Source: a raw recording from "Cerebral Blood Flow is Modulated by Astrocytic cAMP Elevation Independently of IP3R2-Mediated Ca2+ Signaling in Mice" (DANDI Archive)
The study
Astrocytes wrap the brain's blood vessels. The authors ask whether raising astrocyte cAMP changes vessel diameter, and whether this needs calcium release through the IP3 receptor type 2. They express bPAC, a bacterial enzyme that makes cAMP under blue light, in mouse cortical astrocytes by AAV.

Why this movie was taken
It is one of many raw recordings, not chosen for what it shows; the collection compares bPAC mice with controls, and this is a bPAC mouse. Female C57BL/6j, 11 weeks, ketamine-xylazine anaesthesia; somatosensory cortex from above, one-photon macroscope. Pink Flamindo in astrocytes brightens as cAMP rises; vessels are dark and single cells are not resolved. Left: fluorescence. Right: smoothed change from the first 18 s (mid-grey none, white brighter, black dimmer; ±14.4%). Blue light is on 18.9 to 19.9 s; the even flash then is light leaking into the camera. The clip is a 0 to 119.2 s excerpt, 150 frames about 0.8 s apart, each averaging 4 raw frames. Scale not recorded. Bleaching and motion are uncorrected; blood volume, movement and bleaching also change brightness.

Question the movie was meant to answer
Does the astrocyte cAMP signal change after a 1 s blue-light pulse, and if so in which direction, when, where and for how long?

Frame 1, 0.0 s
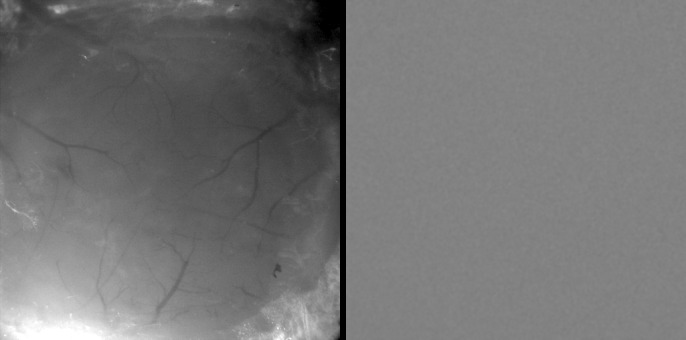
Astrocytes tile this patch of somatosensory cortex, and their endfeet ensheathe its arterioles, capillaries and venules. In these cells cAMP is normally made by adenylyl cyclases, driven largely by noradrenaline acting on β-adrenoceptors and also by adenosine and other Gs-coupled inputs, and phosphodiesterases break it down. Through PKA and Epac, cAMP can alter metabolism and calcium signalling, and perhaps the release of vasoactive molecules from endfeet. bPAC bypasses the receptors: blue light will make the astrocytes synthesise cAMP directly, and in other work the enzyme stays active for some seconds after the light ends. Pink Flamindo should brighten if cAMP rises, although blood volume can also change the signal because haemoglobin absorbs light.

The cortex is now at rest, about 19 s before the pulse. The astrocyte signal forms a diffuse haze, pooled from many cells and depths, and branching surface vessels cross it as shadows. The brighter tissue along one edge cannot be read as higher cAMP, since expression, illumination and window-edge tissue also set raw brightness. The change map is nearly uniform, so no region departs from baseline, though this frame is itself part of that baseline. Ketamine-xylazine probably keeps noradrenergic drive low, as xylazine suppresses noradrenaline release.

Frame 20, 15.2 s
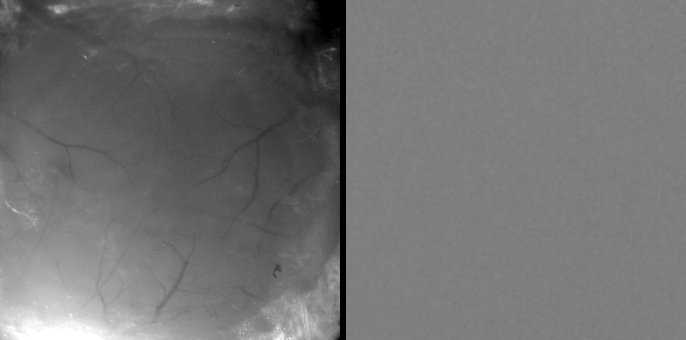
The astrocytes hold cAMP about steady through these 15 s before the pulse, with synthesis and phosphodiesterase breakdown probably in balance. Pink Flamindo shows no local rise, spreading wave or change along the vessels, and the vessel pattern stays in place. The change map at most darkens very slightly and evenly, by a small fraction of its ±14.4% range. Such a faint drift across the whole cortex fits bleaching of the sensor better than a fall in cAMP, though a slow shift in blood volume could add to it.

The lack of a rise also suggests that the light exciting Pink Flamindo is not progressively driving bPAC. It cannot exclude a constant raised cAMP level from weak dark activity of the enzyme, because the map shows only change from this same baseline. A later brightening would therefore have to overcome any slight downward drift.

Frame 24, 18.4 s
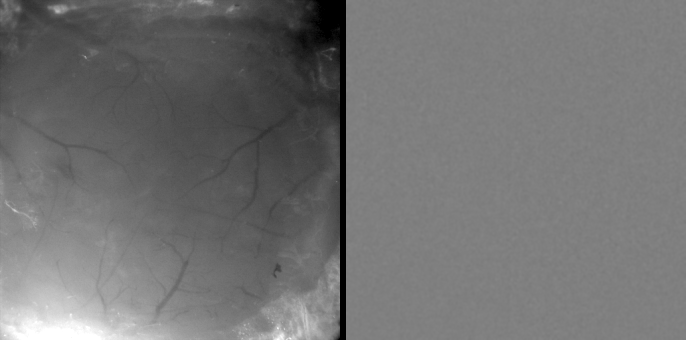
The astrocytes stay at their resting cAMP level up to the last half second before the blue pulse. Pink Flamindo shows no rise, fall or local hotspot between 15.2 and 18.4 s: the change map stays an even mid-grey with only fine grain, and the vessels keep their positions with no visible change in calibre at this magnification. The slight darkening noted earlier has not visibly deepened, so any bleaching or blood-volume drift is very small over these few seconds.

This quiet tells us that no spontaneous cAMP event large enough to show in the pooled signal is under way when bPAC is about to be switched on. Small or opposing changes in individual astrocytes could still average out. Because most of this interval belongs to the reference period, the flat map shows stability rather than the absolute cAMP level. A sustained departure after the flash would therefore stand out from this baseline, though its cause would still need separating from haemodynamic effects.

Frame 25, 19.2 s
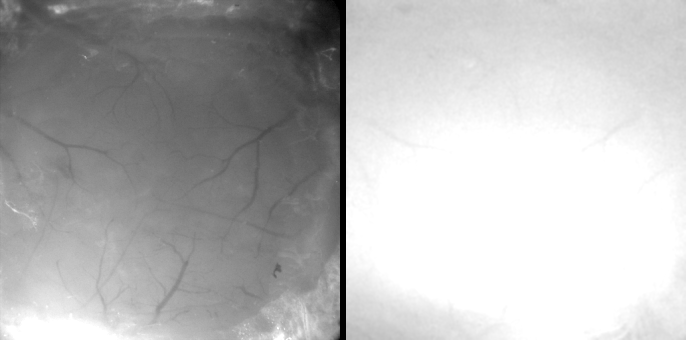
The blue pulse is now on, so bPAC in the astrocytes is probably absorbing light and starting to convert ATP to cAMP, but this frame cannot show that product. The signal jumps across the whole cortex within one 0.8 s step, saturating the change map over a broad central area. That fits blue light leaking into the camera, which would hide any early rise in Pink Flamindo.

The uneven jump does not map cAMP either. It probably combines the profile of the light with baseline brightness, since the same added light makes a smaller percentage change where tissue was already bright. Several surface vessels brighten less than the tissue beside them, plausibly because haemoglobin absorbs blue light, and they show no clear change in calibre.

The astrocytes' answer has to be read once the light is off, when a signal still above baseline could reflect cAMP made by bPAC.

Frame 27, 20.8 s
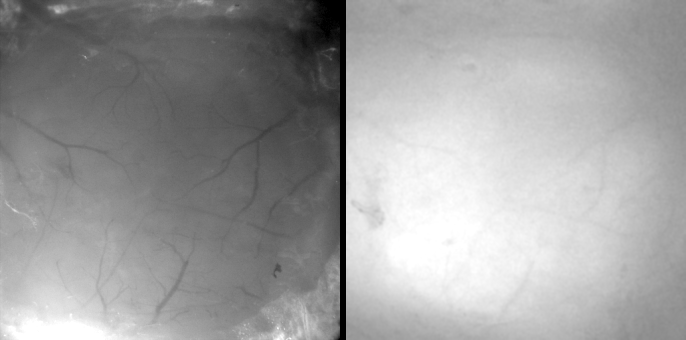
With the blue light off for about 0.9 s, the astrocytes very probably hold newly made cAMP: Pink Flamindo averages about 8% above baseline, with most of the cortex raised. bPAC probably keeps making cAMP for seconds after the light, faster than phosphodiesterases clear it.

The excess falls from 19.2 s to 20.0 s and again by 20.8 s, and this fall is mostly the leaked light ending. A control mouse of the same dataset, given the same pulse, shows a comparable flash that drops through the same two steps and is within about 0.3% of baseline on average at this moment. Pink Flamindo is built on mApple, and other mApple-based sensors brighten transiently after blue light without their ligand (PMC4846379), but that control leaves little room for such photoswitching here. In cultured cells, too, blue light alone barely changed Pink Flamindo (PMC5544736).

The rise is strongest, about 14%, in the cortex to one side of centre, beside the bright edge, and weakest toward the opposite margin. Uneven light or expression could set this gradient, and no spreading wave is visible. Surface vessels brighten about one percentage point less than neighbouring tissue and show no clear change in calibre.

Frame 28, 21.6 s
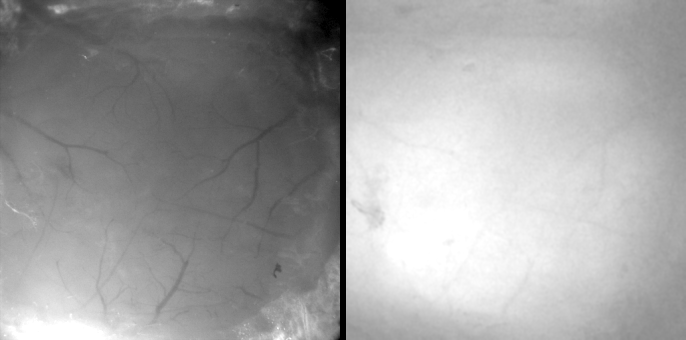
The astrocytes are still accumulating cAMP: Pink Flamindo stops falling and brightens from about 8.1 to 8.6% on average between 20.8 and 21.6 s, more than 1.5 s after the blue light ended. In the control mouse the signal only settles back to baseline over the same step, so this upturn favours continued synthesis by bPAC outpacing phosphodiesterases, though one 0.8 s step is thin evidence.

The gain is small and appears across the whole patch. It is about 1 percentage point in much of the more weakly responding cortex and about 0.4 in the cortex that already stood highest, where a last trace of leaked light or a response already near its top could hide part of it. Because the patch brightens in place without a travelling front, the astrocytes are probably each responding to their own light dose and bPAC level, rather than passing a signal between them.

Surface vessels still change less than nearby tissue and show no clear change in calibre, but a fall in blood volume could also brighten the tissue.

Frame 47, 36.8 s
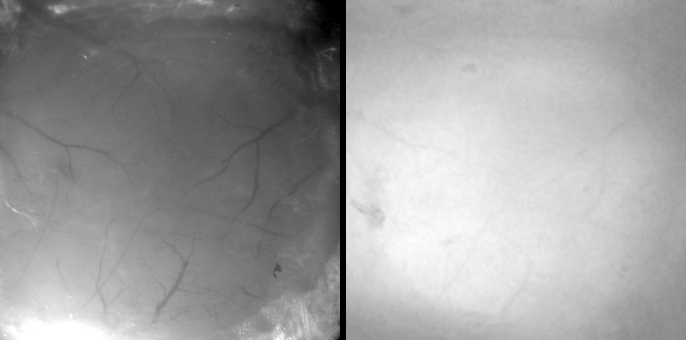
The astrocytes hold a raised cAMP level on a plateau and have only begun to lose it. Pink Flamindo gains slightly more after 21.6 s, stays at about 8.7 to 8.9% on average from 22.4 to about 28 s, and is still at 8% at 36.8 s, about 17 s after the light ended. The cortex with the strongest response tops out near 14.6% at 22.4 s and the weaker cortex near 25.6 s.

In neurons carrying bPAC, a cAMP-gated current falls by half about 10 s after a brief flash (PMC8522238). Continued synthesis during these first seconds, roughly matched by phosphodiesterases, would give such a flat top, as would a sensor or a breakdown pathway working near saturation. The later sag includes some bleaching: a control mouse drifts down by about 0.7 percentage points over the same interval and shows no plateau, so neither leaked light nor photoswitching of the sensor readily explains the sustained signal.

The same regional gradient persists in place, with no travelling front, so cell-to-cell spread is not needed to explain it. Surface vessels show no clear sustained calibre change, though a blood-volume contribution cannot be excluded.

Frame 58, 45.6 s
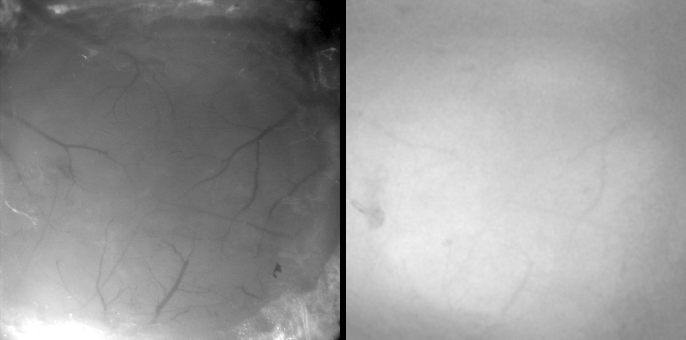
The astrocytes' cAMP now falls more clearly, as phosphodiesterases outpace whatever bPAC activity remains. Pink Flamindo dims from 8.0 to 6.6% on average between 36.8 and 45.6 s, faster than during the plateau, but still stands above baseline over most of the cortex nearly 26 s after the light ended.

The sag has no step or second rise, and it is not confined to the strongest cortex. The cortex toward the margin opposite the bright edge loses about 2 percentage points, roughly a third of its rise, while the strongest cortex loses about 1.6, only an eighth of its own. A control mouse drifts down by only about 0.4 points over this time, so shared bleaching cannot account for most of that similar loss. The weaker cortex is simply further along in its recovery. Breakdown running near its maximum rate, or a sensor response flattened at high cAMP, would make the strongly loaded astrocytes hold their signal longer in this way; the movie does not separate these.

Surface vessels show no clear calibre change.

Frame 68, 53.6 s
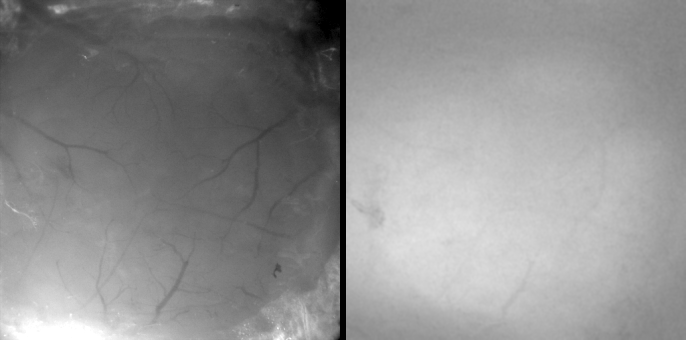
The astrocytes continue to clear cAMP at a nearly constant pace, and bPAC should by now contribute little new synthesis. Pink Flamindo dims from 6.6 to 5.3% on average between 45.6 and 53.6 s, yet about 34 s after the light ended most of the cortex remains above baseline. A loss that does not slow as the signal falls is not a simple exponential tail; breakdown near its maximum rate, or a sensor response that flattens at high cAMP, could produce it.

The strongest patch fades in place, while the cortex opposite the bright edge comes closer to baseline. Each loses about 1.5 to 1.7 points, and the belt between them a little over 2. Bleaching adds little, since a control mouse drifts by only about 0.1 point over this interval. No front of brightening or renewed rise appears, so nothing points to spread between astrocytes.

Surface vessels keep brightening less than the tissue beside them, as expected where blood rather than sensor fills the light path. This contrast flickers slightly but persists, the tissue moves very little, and calibre shows no clear change.

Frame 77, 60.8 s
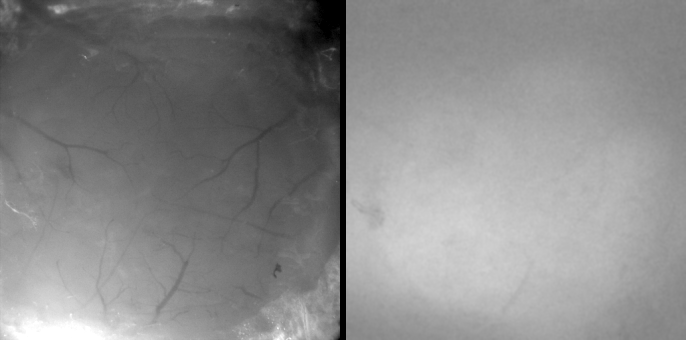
The astrocytes go on clearing cAMP: Pink Flamindo dims from 5.3 to 4.2% on average between 53.6 and 60.8 s, yet about 41 s after the light ended the strongest patch remains about 8% above baseline. With bPAC probably almost inactive, this would reflect phosphodiesterase breakdown, still without the slowing of a simple exponential tail.

The recovery is uneven. The cortex toward the margin opposite the bright edge has lost about three quarters of its rise, while the strongest cortex has lost well under half, so the raised area is shrinking from that margin. A faint, diffuse patch beyond the end of one surface vessel branch, on this retreating border, becomes dimmer than its surroundings, from about 0.2 to 0.4 percentage points over the interval. It may be no more than an uneven part of the border. A local rise in capillary blood volume or faster clearance by those astrocytes could also do this; the pooled signal cannot separate them.

Surface vessels show no clear calibre change, and no renewed rise appears.

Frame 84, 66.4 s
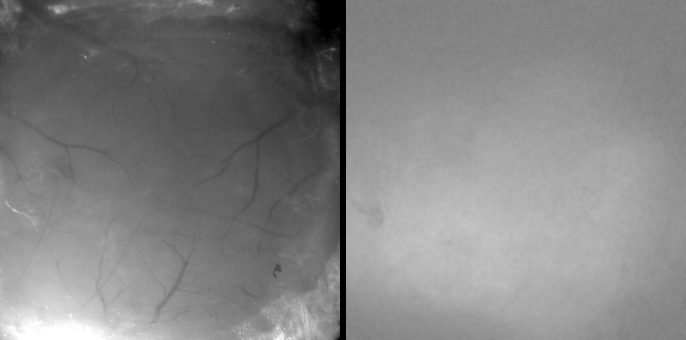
The astrocytes clear cAMP faster where most was gained. Pink Flamindo falls from 4.2 to 3.0% on average between 60.8 and 66.4 s, one of the quicker stretches of the decline. The strongest cortex loses about 1.7 percentage points and the weakly responding margin only about 0.9 as it nears baseline. That difference is what phosphodiesterase breakdown of unequal cAMP loads predicts and what a shared drift such as bleaching does not. About 46 s after the light ended, the strongest patch still stands about 6% above baseline.

One small spot keeps a rise up to about a third smaller than the cortex around it, and it overlies a bright filament near the window edge. That structure is probably autofluorescent tissue with little sensor, so its steady light dilutes the percentage change. Its weaker response argues against a uniform change in illumination.

The diffuse patch beyond the vessel branch stays slightly dimmer in place, without clear spread. Surface vessels show no clear calibre change.

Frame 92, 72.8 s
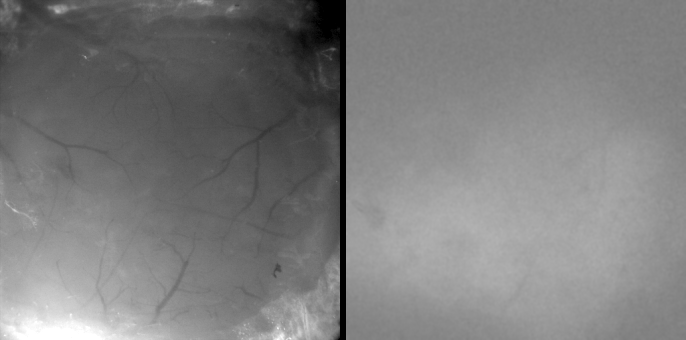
The astrocytes in the strong cortex lose cAMP at about their fastest pace, with no visible renewed synthesis. Pink Flamindo there falls from about 6.3 to 4.4% between 66.4 and 72.8 s, three times the loss at the weakly responding margin, which is now at baseline. Breakdown of a larger remaining cAMP load explains this contrast well, while bleaching or a field-wide blood-volume shift would not. About 53 s after the light ended, the strongest cortex remains clearly raised.

The small spot over the bright filament also stands out less as the cortex around it falls toward its level, so the sensor-rich tissue is losing signal.

A second faint, diffuse dimmer patch lies within the strong cortex, about half a percentage point below its surroundings and still deepening. It stays put while the cortex around it loses signal, so it is probably recovering a little faster, through a local rise in capillary blood volume or faster clearance by its astrocytes. Vessel traces fade along with the tissue response, and no vessel clearly changes calibre.

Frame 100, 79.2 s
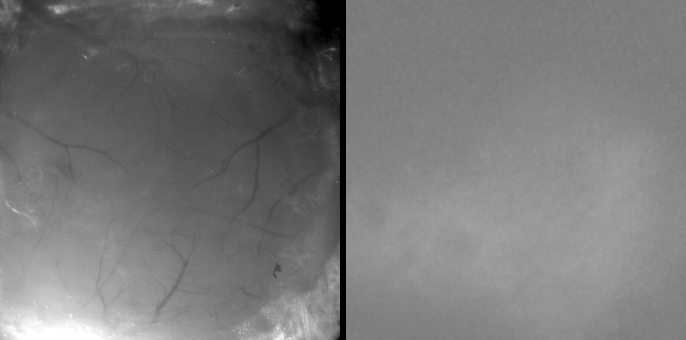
The astrocytes keep clearing cAMP, and about 59 s after the light ended most of the earlier rise is gone. Pink Flamindo dims from 2.0 to 1.0% on average between 72.8 and 79.2 s. The weakly responding margin is now slightly below baseline, while the strong cortex remains about 2.5% above it. The strong cortex again loses more than the margin, as phosphodiesterase breakdown predicts and a uniform drift does not. What is left is no longer centred on the original maximum but forms a band reaching toward the side window edge, where signal is being lost more slowly.

The dimmer patch within the strong cortex keeps its contrast of about half a percentage point, in place and with diffuse edges, while the cortex around it falls. If its astrocytes had simply gained less cAMP, the contrast should shrink as the surroundings fall, as it does at the bright filament. The patch is therefore probably further along in recovery, through a local rise in capillary blood volume or faster clearance. No surface vessel clearly changes calibre.

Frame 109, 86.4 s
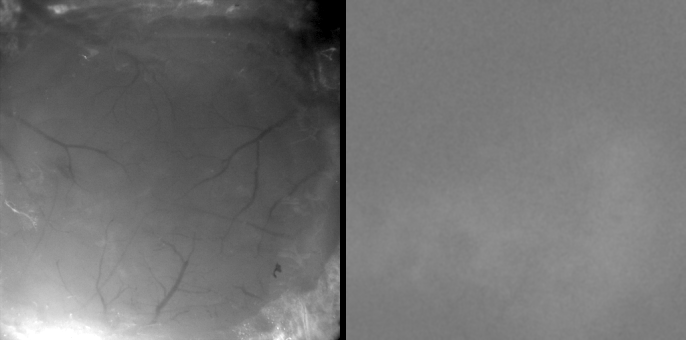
The astrocytes have little of their extra cAMP left to clear. About 66 s after the light ended, the average Pink Flamindo signal has just returned to its pre-pulse level, having dimmed from 1.0 to 0% between 79.2 and 86.4 s with no renewed rise. The remaining excess, about 1% or a little more, is highest toward the side window edge, in cortex that responded only moderately, and no longer at the original maximum, which is down to about 0.7% or less. Astrocytes there lose their signal later, perhaps because they received more light or clear cAMP more slowly.

The weakly responding margin has dipped to about 0.8% below baseline. This more likely reflects bleaching or blood volume than cAMP falling below rest, and the same drift elsewhere would make the remaining cAMP rise look smaller than it is.

The residue fades in place, with no sign of spread between astrocytes. The dimmer patch within the strong cortex persists but its contrast now begins to shrink slightly as the cortex around it catches up. No surface vessel clearly changes calibre.

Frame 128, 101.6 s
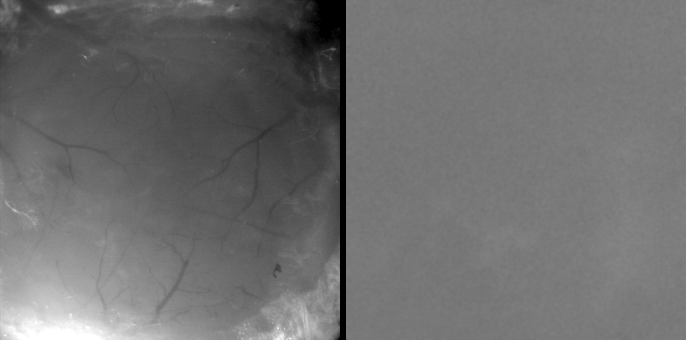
The astrocytes have probably cleared nearly all the extra cAMP. By 101.6 s, about 82 s after the light ended, Pink Flamindo is slightly below its pre-pulse level over most of the cortex, by about 0.7% on average. The broad excess goes mainly between 86.4 and about 97 s, interrupted from about 87 to 91 s by a brief, field-wide wobble of about 0.2% that is too small and even to mean renewed synthesis, and the signal then changes little. This slowing as the excess runs out is what phosphodiesterase clearance would produce. The last broad residue lies along the side window edge.

The weakly responding margin stays about 0.8% below baseline. Because bleaching or blood volume could lower the whole signal like this, brightness alone does not prove that cAMP is fully back at rest.

A faint patch near the fine branches of one lower vessel is slightly brighter than its surroundings, by only about 0.2 percentage points. It keeps this small contrast while the cortex around it falls, and so stands out without brightening itself. It is more likely a remnant of the response, or a local blood-volume difference, than new synthesis. The dimmer patch has largely blended in, as the cortex around it catches up. No surface vessel clearly changes calibre.

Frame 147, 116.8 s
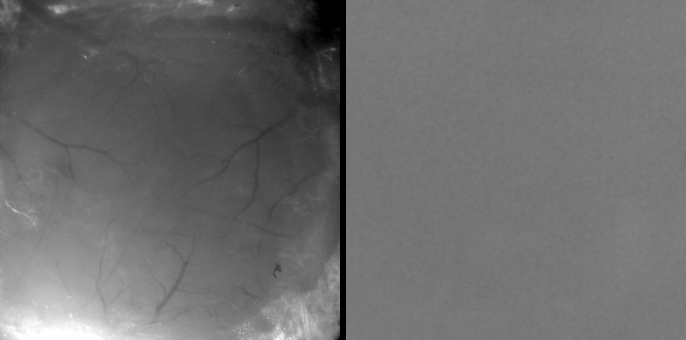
The astrocytes are probably back near their resting cAMP level and stay there. About 97 s after the light ended, Pink Flamindo is nearly uniform and about 1% below its pre-pulse level, with no renewed rise; it settles there by about 105 s and then only wobbles. The faint patch beside the fine vessel branches fades slowly in place, to about half its contrast by 116.8 s. That fits a last remnant being cleared, or a local blood-volume difference evening out, and argues further against new synthesis there. A broad, very faint excess near one window edge persists without spreading, and is too small to assign to cAMP.

The slight overall deficit probably reflects bleaching or blood volume rather than cAMP falling below rest: a control mouse sinks further, by nearly 3%, over the same recording time.

The movie thus shows one in-place rise after the pulse, fading until about 100 s. Synthesis by bPAC followed by phosphodiesterase breakdown explains this well, and the absence of any such rise in that control makes leaked light or sensor photoswitching unlikely as its cause, with the limit that it is one animal. No surface vessel clearly changes calibre.

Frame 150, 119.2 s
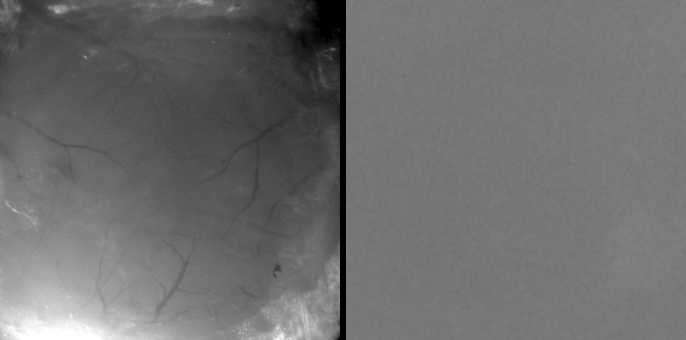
The astrocytes probably stay near their resting cAMP level: Pink Flamindo does not visibly change between 116.8 and 119.2 s, beyond flicker no larger than that between neighbouring moments. About 99 s after the light ended, the signal remains nearly uniform and about 0.9% below its pre-pulse level. The deficit does not deepen over these 2.4 s, but the interval is too short to tell a slow bleaching drift from a settled shift in blood volume.

The very faint excess near one window edge stays in place without growing, so nothing suggests a second wave of synthesis or delayed spread between astrocytes. This flat ending fits bPAC having switched off and phosphodiesterases having cleared its product. No surface vessel visibly changes calibre, although dilation too small to resolve here, or confined to deeper arterioles and capillaries, would be missed.

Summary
Astrocytes set cAMP by balancing adenylyl cyclase synthesis against phosphodiesterase breakdown; in this mouse, blue light adds synthesis through bPAC. From 0 to 18.4 s the pooled astrocyte signal stayed almost flat, with no spontaneous event. The pulse at 18.9 to 19.9 s hid any immediate response behind leaked light. By 20.8 s, with the light off, Pink Flamindo averaged 8% above baseline, most strongly beside the bright window edge. It rose slightly further to a plateau of about 9% from 22.4 to 28 s, was still 8% at 36.8 s, then fell at a nearly constant pace to 5.3% at 53.6 s, 1% at 79.2 s and baseline at about 86 s. The last local excess was nearly gone by 101.6 s, and the movie ended nearly uniform about 1% below baseline, probably through bleaching or blood volume. bPAC synthesis outlasting the pulse, followed by phosphodiesterase clearance, probably explains this course. No front of brightening travelled between astrocytes; recovery came first toward the margin opposite the bright edge and last toward the side window edge. No surface vessel clearly changed calibre.

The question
Yes: the astrocyte signal rises after the pulse, as increased cAMP would make it do. The rise is already present at 20.8 s over most of the field, peaks between 22.4 and about 26 s at about 9% on average, near 14.6% in the strongest cortex and about 4% in the weakest corner, and falls halfway by about 62 s. It lasts about 65 s on average and about 80 s in the slowest cortex. The true onset is hidden by leakage. A control mouse of the same dataset, given the same pulse, shows the flash but is within about 0.3% of baseline on average at 20.8 s and then only drifts slowly down, while other bPAC recordings show the same plateau and fall. Leaked light, bleaching and sensor photoswitching therefore do not readily explain the rise. One control animal is a limit, and a blood-volume share driven by bPAC itself remains possible.

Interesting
1. The signal does not decay like a simple exponential: it holds a plateau, then the strongest cortex loses signal faster at 60 to 80 s than at 30 to 45 s. Phosphodiesterases working near maximum rate, or a sensor response flattened at high cAMP, could cause this (moderately sure). A recording from the same mouse with a 3 s pulse falls halfway later, at about 75 s. Grade the pulse length, add a phosphodiesterase inhibitor, and compare a sensor of different affinity.

2. Recovery has a map of its own. The half-fall comes at about 51 s opposite the bright edge, 67 s in the strongest cortex and 72 s toward the side window edge, where the response was only moderate. Three other bPAC recordings checked also recover first on the same side of the picture, so uneven blue light may set the duration, with expression or clearance as alternatives (low confidence). Map light, bPAC and sensor, and rotate the light source.

3. A diffuse patch in the strong cortex becomes dimmer than its surroundings, mainly from about 55 to 73 s, by about half a percentage point, then blends in by about 102 s. Local capillary blood volume or faster clearance could explain it (low confidence). Repeat pulses with simultaneous haemoglobin imaging, and measure capillaries by two-photon microscopy.

